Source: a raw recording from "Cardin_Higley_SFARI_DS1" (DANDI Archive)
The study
MeCP2 regulates gene expression; its loss causes Rett syndrome and its excess MECP2 duplication syndrome. The authors imaged large-scale neocortical activity in awake, head-fixed control, MeCP2 knock-down and MeCP2 overexpression mice.

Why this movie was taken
One of many recordings for comparing these groups; this excerpt was not chosen for its content. Female mouse 20030, CRISPR MeCP2 knock-down, day 1, session 1: spontaneous activity with air puffs at unlisted times, so a puff may or may not fall here. Dorsal neocortex, both hemispheres from above; GCaMP (470 nm) brightens with pooled activity of many cells; blood-flow corrected by the authors. Left: fluorescence, fixed contrast. Right: dF/F from each pixel's clip mean, smoothed, -2.2% (black) to +4.4% (white). 200 frames, 0-59.7 s, about 0.3 s apart, each averaging 3 raw frames (10 Hz). Face movement (0-100 session scale, 2 s means): 71-78 at 0-6 s; 3-17 at 6-28 s; rising from 30 at 28 s to 81-91 at 34-40 s; 21-29 at 40-46 s; then 5-16. Wheel speed not listed. Limits: lines subsampled and interpolated; no added motion or bleaching correction; midline and rear-vein changes are likely residual blood signal, mottling is noise. Scale not recorded; view may be rotated or mirrored.

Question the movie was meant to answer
How does cortical fluorescence vary over space and time in this awake animal, and does it relate to face movement?

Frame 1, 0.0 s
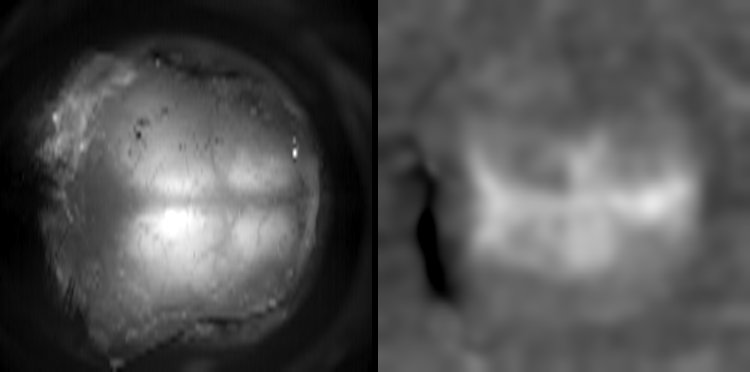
The system is the dorsal neocortex of an awake, head-fixed mouse, with the two hemispheres lying on either side of the midline sinus. Its sensory, motor and association areas are linked by local, callosal and thalamic connections. GCaMP brightens when calcium enters active cells, so each pixel pools many cell bodies and processes, with slower kinetics than spiking. In other awake mice, movement and arousal, partly through cholinergic and noradrenergic input, shift activity across much of the cortex. This recording asks how such activity varies with facial movement when MeCP2, a chromatin-binding regulator of gene expression, is knocked down; one animal cannot show what the knock-down changes.

The animal starts in an active state: the face score is 71-78 over the first six seconds. Medial cortex on both sides is above its clip average, with a broad patch in one hemisphere and a narrower one opposite, while lateral cortex stays nearer average. This fits bilateral, regionally uneven activation, probably linked to the behavioural state, although one frame cannot show timing or cause. The strongest signal follows the midline and flares at its ends, so it probably includes residual blood signal. Unequal resting brightness across the cortex may reflect expression or optics as much as activity.

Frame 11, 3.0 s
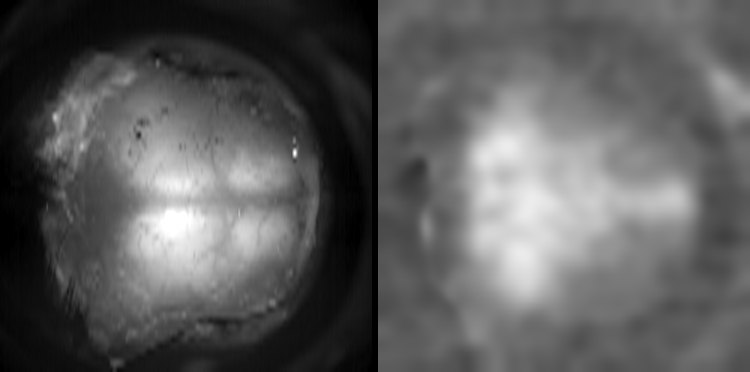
The cortex shifts from a midline-weighted state to a bilateral activation of one end of the dorsal surface. Medial cortex brightens at 0.6 s, then dims and becomes more diffuse by 1.5-2.1 s. Between 2.4 and 3.0 s, paired regions in both hemispheres rise together and extend well away from the midline, while cortex toward the other end does not join in and slips slightly. That end is probably posterior, judging by the branching vein-like signal there earlier, so visual and retrosplenial areas are candidates.

A rise within about 0.6 s fits synchronous calcium entry into many cells, perhaps through shared thalamic drive and callosal coupling. What is new is its lateral spread: medial cortex at this end was just as high at 0.6 s. That spread makes residual blood signal a weaker explanation, though the streak persisting at the opposite end still looks vascular. Face movement stays high throughout (71-78 in 2 s means), so sustained movement alone does not account for the timing; a brief movement, an unlisted puff or spontaneous activity could.

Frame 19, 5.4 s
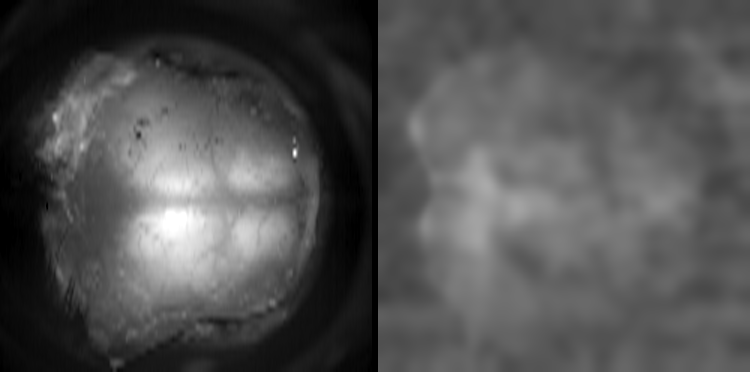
The posterior activation ends quickly, and a second, wider activation follows before the cortex dims. Paired lateral regions in both hemispheres are still elevated at 3.3 s but have mostly faded by 3.9 s. Loss on both sides within about 0.9 s fits a brief, shared burst in which firing falls and calcium is cleared from the cells, with GCaMP's slow decay probably prolonging the apparent response. The fading patches expose a midline signal that forks at this end, resembling the sagittal sinus meeting the transverse sinuses. This strengthens the posterior assignment and suggests that part of the central signal at 3.0 s was vascular.

Cortex stays diffusely elevated, easing to about +1.3% by 4.8 s. At 5.1 s it brightens again in one step to about +2%, close to the 3.0 s mean, but now frontal and lateral areas take part as well as medial ones. So general a rise fits arousal or movement feedback reaching many areas better than another posterior burst. By 5.4 s it has collapsed to about +0.7%, just before the lower face score after 6 s; arousal may already be waning, but one drop cannot establish that. Brief changes along the posterior margin, outside cortex, probably come from moving tissue behind it.

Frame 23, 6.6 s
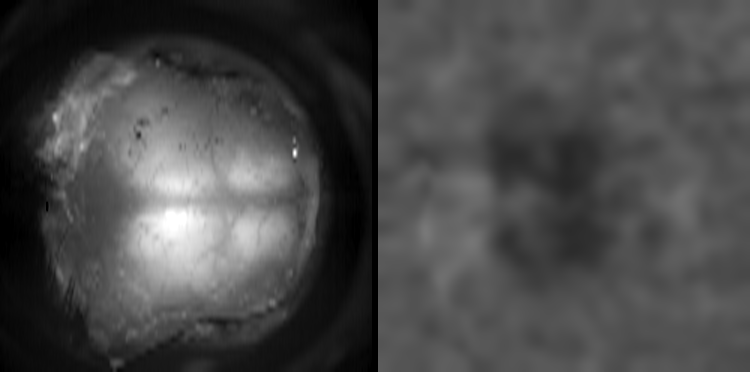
The cortex drops out of its elevated state just as face movement falls from 71-78 to the 3-17 range. The largest step was the dimming at 5.4 s, which is never made good: at 5.7 s the decline only pauses, with faint paired anterior patches, before central cortex in both hemispheres dips below its clip average at 6.0 s. By 6.6 s this has deepened into paired medial troughs. Anterior and lateral cortex only return to near average.

This pattern fits reduced firing in shared medial networks, perhaps retrosplenial, parietal and hindlimb/trunk areas, as movement-related and neuromodulatory drive wanes. The decline therefore begins within the last high-movement average (73 for 4-6 s), but 2 s face averages cannot show which changed first. The midline darkens less than the flanking cortex, which argues against a purely sinus signal, although imperfect blood correction could contribute. The trough is relative to the clip mean, so it shows lower activity, not necessarily active inhibition. The posterior fork fades more slowly, consistent with a vascular source.

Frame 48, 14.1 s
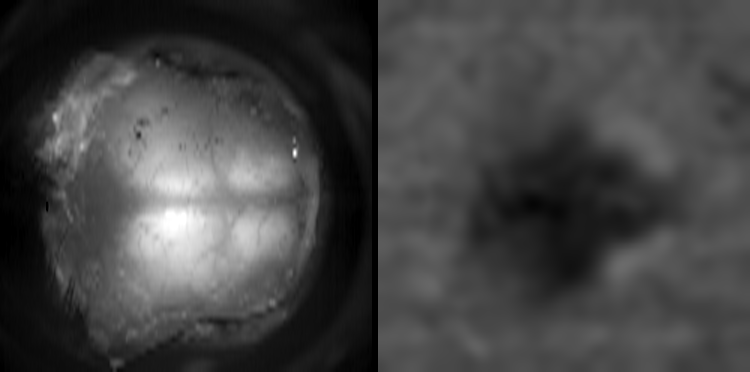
The cortex stays in a low-activity medial state while the face is quiet (5-17), but the state fluctuates. By 7.5-7.8 s the trough deepens sharply in paired posterior-lateral foci, larger in one hemisphere, and by 9.0 s these have largely recovered to a shallower, diffuse dip. Their bilateral placement off the midline, probably in or near visual cortex, and their brevity fit a synchronous drop in firing, perhaps a down-state-like pause; active inhibition and loss of excitatory drive look alike here.

The medial dip then persists through 9.3-11.1 s, deepest centrally at 10.8 s, and lifts in a single 0.3 s step at 11.4 s. Small paired anterior-lateral patches appear at its edge just before, and bilateral strips of about +1% follow at 11.4-12.3 s, possibly in frontal motor and neighbouring somatosensory areas. They are brief: by 13.5 s frontal cortex is itself below average, and only weak strips return at 14.1 s as the medial trough deepens again. The later troughs cross the midline and the last extends anteriorly, so residual blood signal may contribute more. In other mice, quiet wakefulness carries slow, synchronous fluctuations; here low face movement accompanies the trough without setting its timing.

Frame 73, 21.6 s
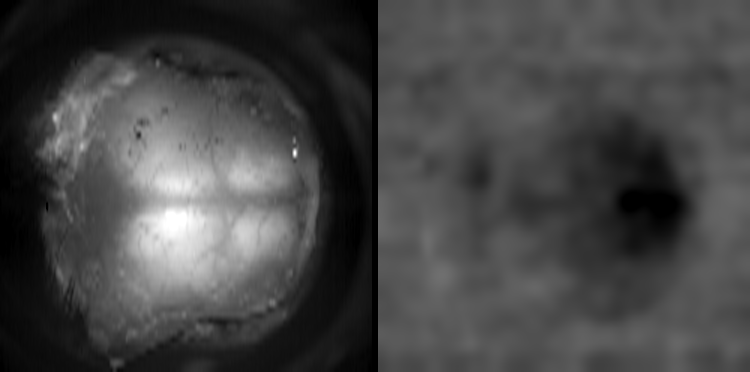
Frontal cortex pulses briefly and then sinks into a trough while the face stays quiet (5-15), so the cortex reverses its pattern from front to back. At 14.7 s the frontal areas are as low as medial cortex; at 15.3-15.6 s paired anterior-lateral bands, perhaps motor and neighbouring somatosensory cortex, rise to about +1.5% at their peaks while the medial-posterior trough eases. They are gone by 15.9 s, return at 16.5 s as narrow bands beside a dimmer midline, and are gone again at 16.8 s. Such short, paired pulses fit brief volleys shared by the hemispheres, although residual pulse or breathing signal could add to single-sample changes.

Most cortex is near average by 18.0 s. A small focus in mid-lateral cortex of one hemisphere brightens at 18.9 and 19.5 s without a match opposite, fitting local firing. Anterior cortex meanwhile dims, and by 20.4-21.6 s a trough spans both frontal areas, while posterior-medial cortex is only mildly low. Its bilateral spread fits a shared fall in frontal drive. The anterior midline core, however, darkens to the display floor and follows the sinus, so its depth is probably partly residual blood signal. Low face movement thus accompanies opposite frontal states, so quietness does not specify one cortical pattern.

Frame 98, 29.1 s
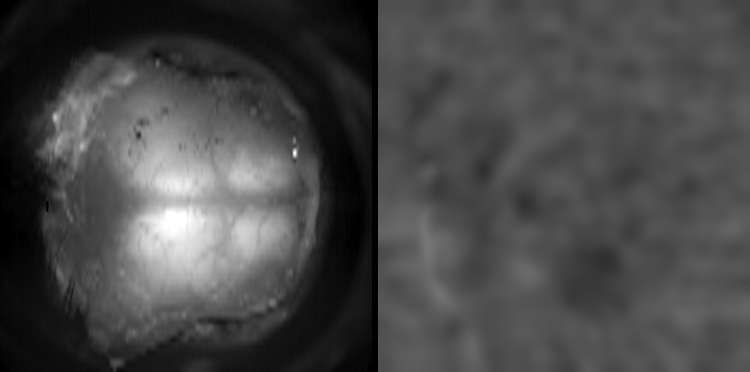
The frontal trough first spreads, then recovers, while the face is still quiet. At 21.9 s medial frontal and central cortex of both hemispheres drop together, about a threefold growth in the area at the display floor, and most of this extra fall is gone by 22.2 s. So brief and broad a dip, reaching beyond the sinus, fits a shared pause in firing, though residual blood signal probably deepens its midline. Both frontal areas then stay low and ease by 24.0-24.3 s, so the end of this trough does not depend on later movement.

Activity then divides into zones. The frontal rim dips again at 24.6-26.4 s with posterior-medial cortex mildly low. At 26.7-27.0 s a faint bilateral arc between them rises slightly above average, probably near the motor-somatosensory border, and is gone by 27.3 s. At 28.5 s paired frontal patches rise to about +1% while posterior-medial cortex and the midline are low, and by 29.1 s these too have gone. The symmetry of both events suggests shared callosal or thalamic drive.

At 29.1 s most cortex is near average, with a weak low patch in one hemisphere. Face movement is starting to rise (30 in the 28-30 s mean), yet no broad activation accompanies it so far.

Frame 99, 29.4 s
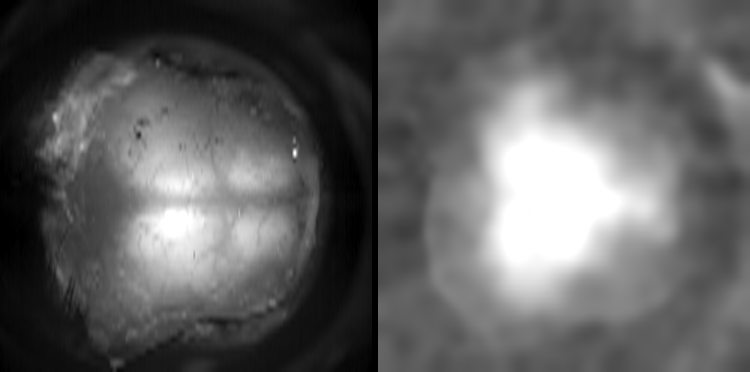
Posterior-medial cortex in both hemispheres abruptly enters its strongest activation so far, rising within one 0.3 s step from near average to beyond the +4.4% display ceiling. The active territory crosses the midline and sends paired lobes sideways at the posterior end, so retrosplenial, parietal and medial visual areas are likely members. The lobed shape recalls the burst at 3.0 s, which suggests the same network firing again. Lateral and most frontal cortex rise only modestly, which argues against a change in illumination.

So fast an onset fits synchronous firing and calcium entry in many cells, probably through shared thalamic drive and callosal coupling; blood-volume responses usually take longer. The narrow anterior extension near the midline could be medial frontal cortex or residual sinus signal. The imaged surface keeps its position, so brain movement does not explain the rise.

The event falls as face movement begins rising (30 in the 28 s bin). An unlisted puff, movement onset or a spontaneous burst could each explain it; 2 s averages cannot order them.

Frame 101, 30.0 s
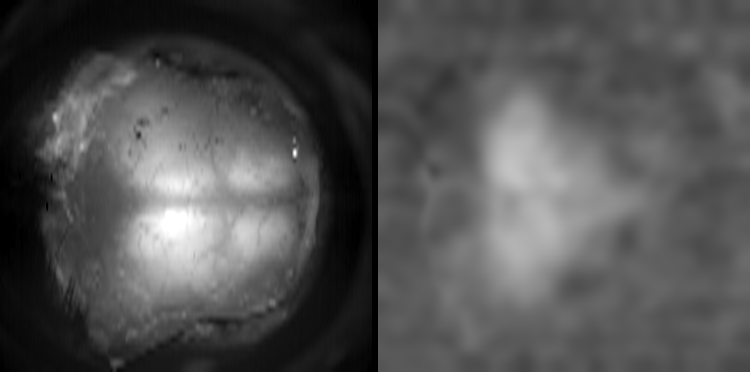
The posterior-medial burst shrinks back to its core and then decays: the firing that drove it probably fell within a few hundred milliseconds, while calcium clearance and GCaMP's slower kinetics leave a fading tail. At 29.7 s posterior-medial cortex is still near its peak, but central, frontal and lateral cortex have already dropped, and the signal resolves into paired foci, one in each hemisphere, with the midline between them dimmer. This favours cortical activity over sinus signal and suggests that the earlier continuity across the midline owed something to the display ceiling and smoothing.

By 30.0 s the core has fallen by almost half or more, to a little over +2%, one hemisphere slightly higher, and the lateral lobes fade last with it. The anterior extension has nearly gone, and the faint rise in lateral and frontal cortex has also subsided, so the burst has not spread into sustained, cortex-wide activation.

The fall is slower than the one-step rise, as expected of the indicator. The response fits a brief movement or an unlisted puff as well as a spontaneous burst, without separating them.

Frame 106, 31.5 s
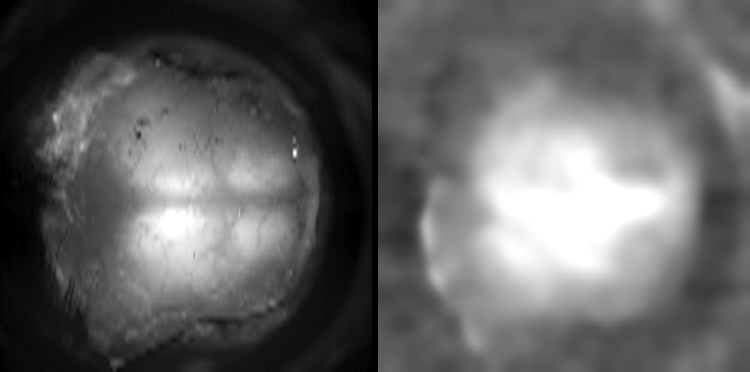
The cortex now enters a broad bilateral activation, distinct from the posterior burst. That burst is essentially gone by 30.6 s, leaving a weak signal at the anterior midline. From 30.9 s medial frontal cortex rises slightly; by 31.2 s both hemispheres are diffusely elevated, and by 31.5 s a large medial territory passes the display ceiling, with a more modest rise reaching lateral cortex and the frontal rim.

Its core lies further forward than the 29.4 s foci, so medial motor and trunk/hindlimb somatosensory areas are probably recruited along with posterior-medial cortex. The build-up over about 0.6 s, then steep rise, fits widespread calcium entry as movement-related feedback and arousal, perhaps cholinergic or noradrenergic, engage many areas together. Face movement is climbing in this period, but its 2 s averages cannot show which leads.

Changes at the posterior margin, outside cortex, suggest that tissue behind the window moves, fitting body or head movement by the animal, but the cortex itself stays in place. The narrow anterior midline extension may include residual blood signal; neither readily explains the whole bilateral rise.

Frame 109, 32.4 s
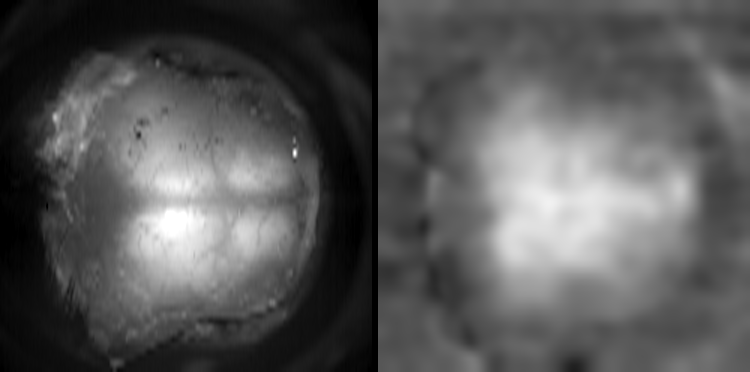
The broad activation passes its peak but settles into a lower, sustained state. At 31.8 s a core spanning both hemispheres still exceeds the display ceiling while posterior-medial cortex beside it has already eased. By 32.1 s the core itself is falling, and by 32.4 s a wide bilateral medial territory remains clearly elevated, with lateral cortex much closer to average.

About 0.9 s after its peak, this response keeps roughly two thirds of its mean height, whereas the posterior burst had lost more than four fifths of its own 0.9 s after 29.4 s. An initial synchronous volley has probably subsided while continued firing, supported by movement feedback and arousal, keeps calcium raised. GCaMP decay from a larger peak could account for some of the tail, but the earlier burst peaked almost as high and decayed far faster. Face movement is climbing toward 81-91, consistent with a developing active state.

The anterior midline band outlasts the core at 32.1 s, so residual blood signal may contribute there. Adjacent bright and dark patches at the posterior margin at 31.8 s suggest moving tissue behind the cortex, making changes at that edge unreliable.

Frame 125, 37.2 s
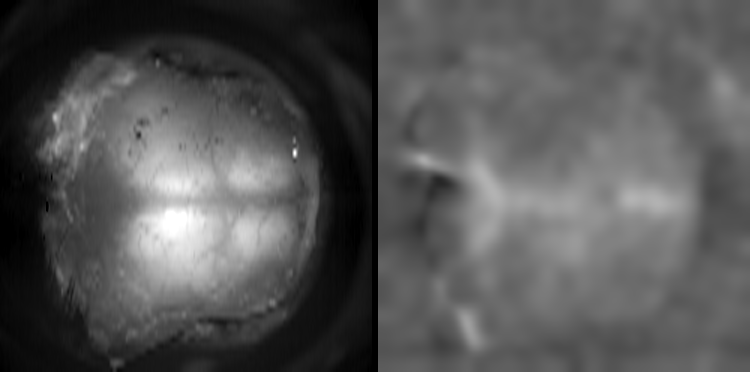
The cortex holds a raised, fluctuating state for more than four seconds while the face moves vigorously. Medial activity eases by 33.9 s but strengthens again from 34.5 s, so renewed firing, not just GCaMP decay, must sustain the plateau. This supports the active state suggested at 32.4 s.

The renewal is a posterior burst. A posterior-lateral area, probably visual or neighbouring association cortex, brightens first in one hemisphere at 34.8 s; by 35.1 s paired posterior lobes are active on both sides, closely matching the burst at 3.0 s and resembling that at 29.4 s. It then turns one-sided: from 35.4 s the first hemisphere drops while the other stays high, most unequally at 35.7 s, and the two are nearly level again by 36.6 s. A shared burst followed by local drive to one side would fit. The posterior margin changes strongly at 35.4-35.7 s, and the late focus lies near dark surface specks, but the cortex shows no displacement that would create the asymmetry.

At 37.2 s most cortex is only about 1% above average, leaving the midline and posterior fork exposed as probable residual blood signal. Face scores stay at 81-91, so vigorous movement does not hold the cortex at a fixed level.

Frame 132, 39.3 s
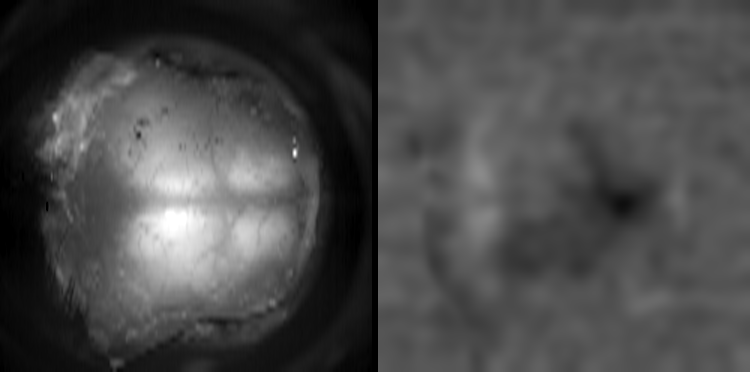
The cortex rises once more within its active state, then drops out of it before the face score falls. Both hemispheres brighten again by 37.5 s, so the dip at 37.2 s was a lull. At 37.8 s the strongest rise spans posterior cortex on both sides, probably visual and retrosplenial areas, in much the same lobed shape as at 35.1 s; by 38.4 s it has left the lateral flanks, and the remaining activity is more medial and further forward. That could be areas firing in sequence or posterior areas simply fading first.

By 38.7-39.0 s most cortex is near average, fitting reduced firing and calcium clearance. At 39.3 s a branched trough deepens around the anterior midline, with a milder posterior-medial dip in one hemisphere. The branching suggests delayed vessel dilation and residual blood signal, while the broader dip may reflect lowered firing. Face scores remain 81-91 until 40 s, so the cortical decline probably precedes the drop in movement, though 2 s averages blur the order.

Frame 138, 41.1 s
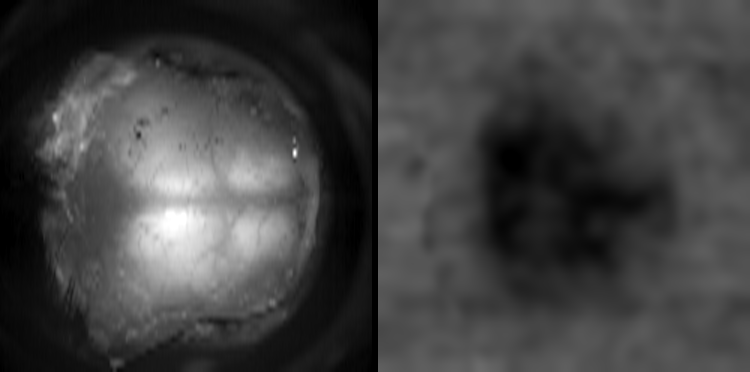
The cortex leaves its active state in two stages, ending in a wide medial trough about as extensive as the one at 21.9 s but centred further back. At 39.6 s the dip around the anterior midline deepens and spreads into adjoining medial cortex, then eases by 40.2 s. A separate bilateral decline begins at 40.5 s and falls through 40.8 to 41.1 s across posterior-medial and central cortex, strongest in a posterior-lateral focus of one hemisphere. Lateral cortex dips only slightly.

This last fall takes about 0.6 s, in two steps of similar or increasing size, which fits a synchronous drop in firing as shared excitatory drive lapses. Its posterior-lateral focus resembles the 7.8 s trough; vessel dilation is usually slower. Residual blood signal after the long activation may still deepen the anterior midline extension, which follows the sinus.

Face scores fall from 81-91 to 21-29 around 40 s, so the broad trough accompanies the lower-movement state, as near 6 s. The first dip began earlier, and 2 s averages cannot show whether movement or arousal drives the second.

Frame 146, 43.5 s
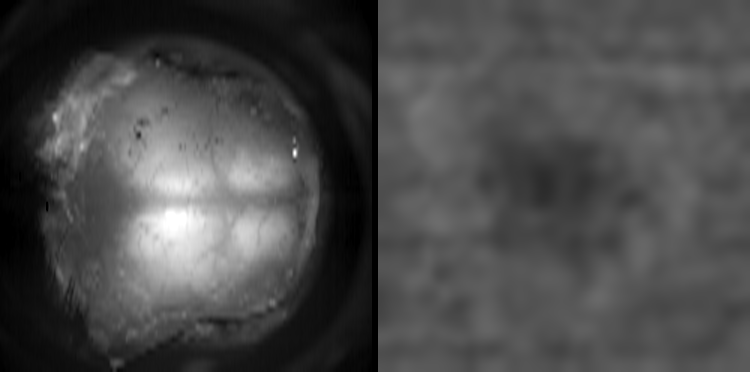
The medial trough bottoms out and then lifts gradually, so firing in the shared posterior-medial network probably resumes piecemeal and not in one volley. It stays at its floor from 41.1 to 41.7 s, first deepest along its posterior border, including the posterior-lateral focus in one hemisphere, and by 41.7 s equally deep centrally. All of it eases somewhat at 42.0 s, the focus by about a third, while the anterior midline extension remains visible. From 42.6 s the remaining dip becomes shallower and more even, sags slightly at 43.2 s, and by 43.5 s only a weak medial patch persists, mainly in one hemisphere.

Recovery takes about 2 s, against roughly 0.6 s for the fall. GCaMP usually rises faster than it decays, so the indicator does not readily explain this slow return; staggered recovery of excitatory drive or slow residual blood signal could. The anterior midline remnant at 43.2 s favours some vascular contribution there.

Face scores stay at 21-29, so vigorous movement is not needed for the cortex to return toward average.

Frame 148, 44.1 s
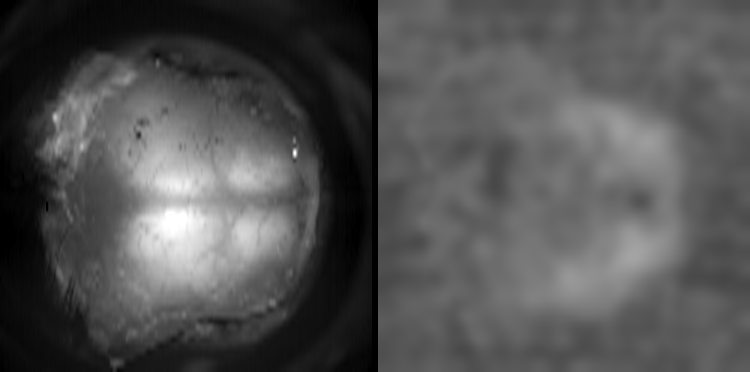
Frontal and anterior-lateral cortex of both hemispheres activate together, while the medial trough ends. By 43.8 s a faint bilateral arc rises around the frontal margin and most of the central dip has gone. By 44.1 s the arc is a clear pair of bands, roughly +2% at their peaks, with central cortex somewhat less than 1% above average. Motor and neighbouring somatosensory areas are likely members, so shared thalamic or callosal drive probably raises firing there first or most strongly.

The gradual return seen up to 43.5 s thus gives way to a fresh volley led by anterior cortex. A small dark spot between the bands lies on the midline sinus and is probably residual blood signal, whereas a low strip at the posterior border of one hemisphere suggests that recovery there lags.

The pattern resembles the brief frontal bands of 11.7, 15.6 and 16.5 s but involves more cortex, and face scores of 21-29 show that it does not require vigorous facial movement, though a brief movement or puff remains possible.

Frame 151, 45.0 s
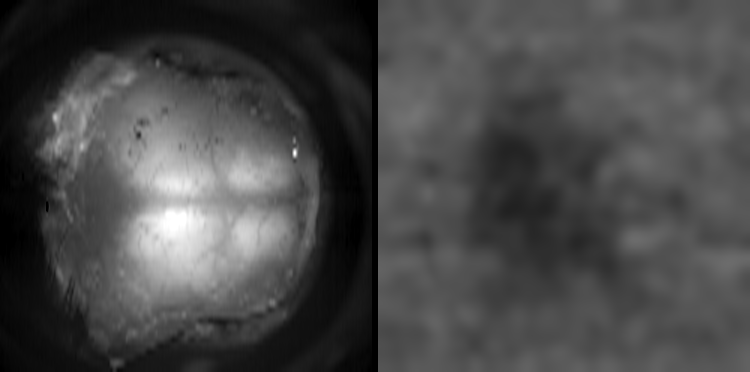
The frontal volley collapses and posterior-medial cortex falls back into a low state, so the recovery at 44.1 s was only a brief interruption. The activation's lateral arms fade first, leaving paired foci by 44.4 s on either side of the anterior midline, probably in medial frontal motor cortex. These are nearly gone by 44.7 s, which fits a short shared burst followed by calcium clearance, with the foci either firing longest or simply decaying from a higher peak.

As they fade, low patches appear in posterior cortex of both hemispheres, stronger on the side whose posterior border had lagged at 44.1 s. By 45.0 s they merge into a trough of roughly -1% that crosses the midline, while lateral cortex stays near average and small frontal remnants persist. Loss of shared excitatory drive is a likely cause; active inhibition or residual blood signal at the midline could add to it. Face scores are still 21-29, so the 2 s averages reveal no movement change matching this front-to-back reversal.

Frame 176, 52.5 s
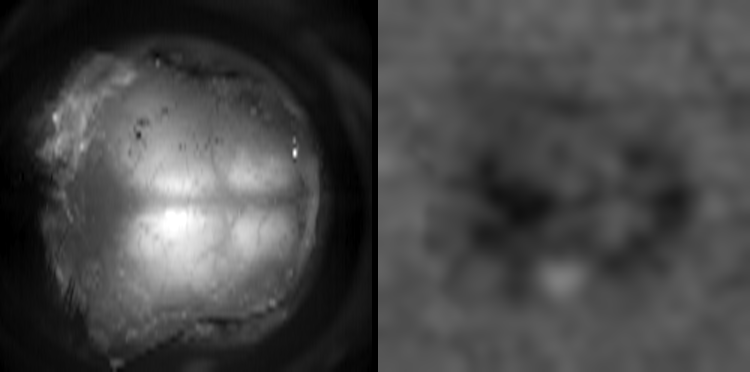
The cortex settles into a prolonged low state that brief local activity interrupts. The posterior trough deepens across both hemispheres to about -1.6% by 45.6-45.9 s, still within the 21 face average, so it precedes the lower scores (6-16) after 46 s. By 46.5 s it reaches forward along the midline and into frontal cortex. Small paired lateral and frontal patches flicker on at 47.1 and 47.7 s while the posterior trough persists; it eases by 48.9 s, returns broadly by 50.1 s and is shallower again at 50.4-51.3 s. This waxing and waning fits slow shared fluctuations in excitatory drive during quiet wakefulness, as at 6-15 s, more than a steady loss of signal.

At 51.9 s frontal cortex joins a wide trough of both hemispheres, and most of it lifts within 0.3 s. At 52.2-52.5 s the deepest remaining dips lie near both ends of the midline, where residual blood signal probably contributes. A compact focus of about +1% meanwhile appears in mid-lateral cortex of one hemisphere, with no match opposite, at the site that brightened alone at 19.5 s. Its position suggests somatosensory cortex, so local firing, perhaps from one-sided touch or limb movement, is likelier than shared arousal; an area-specific spontaneous burst is also possible.

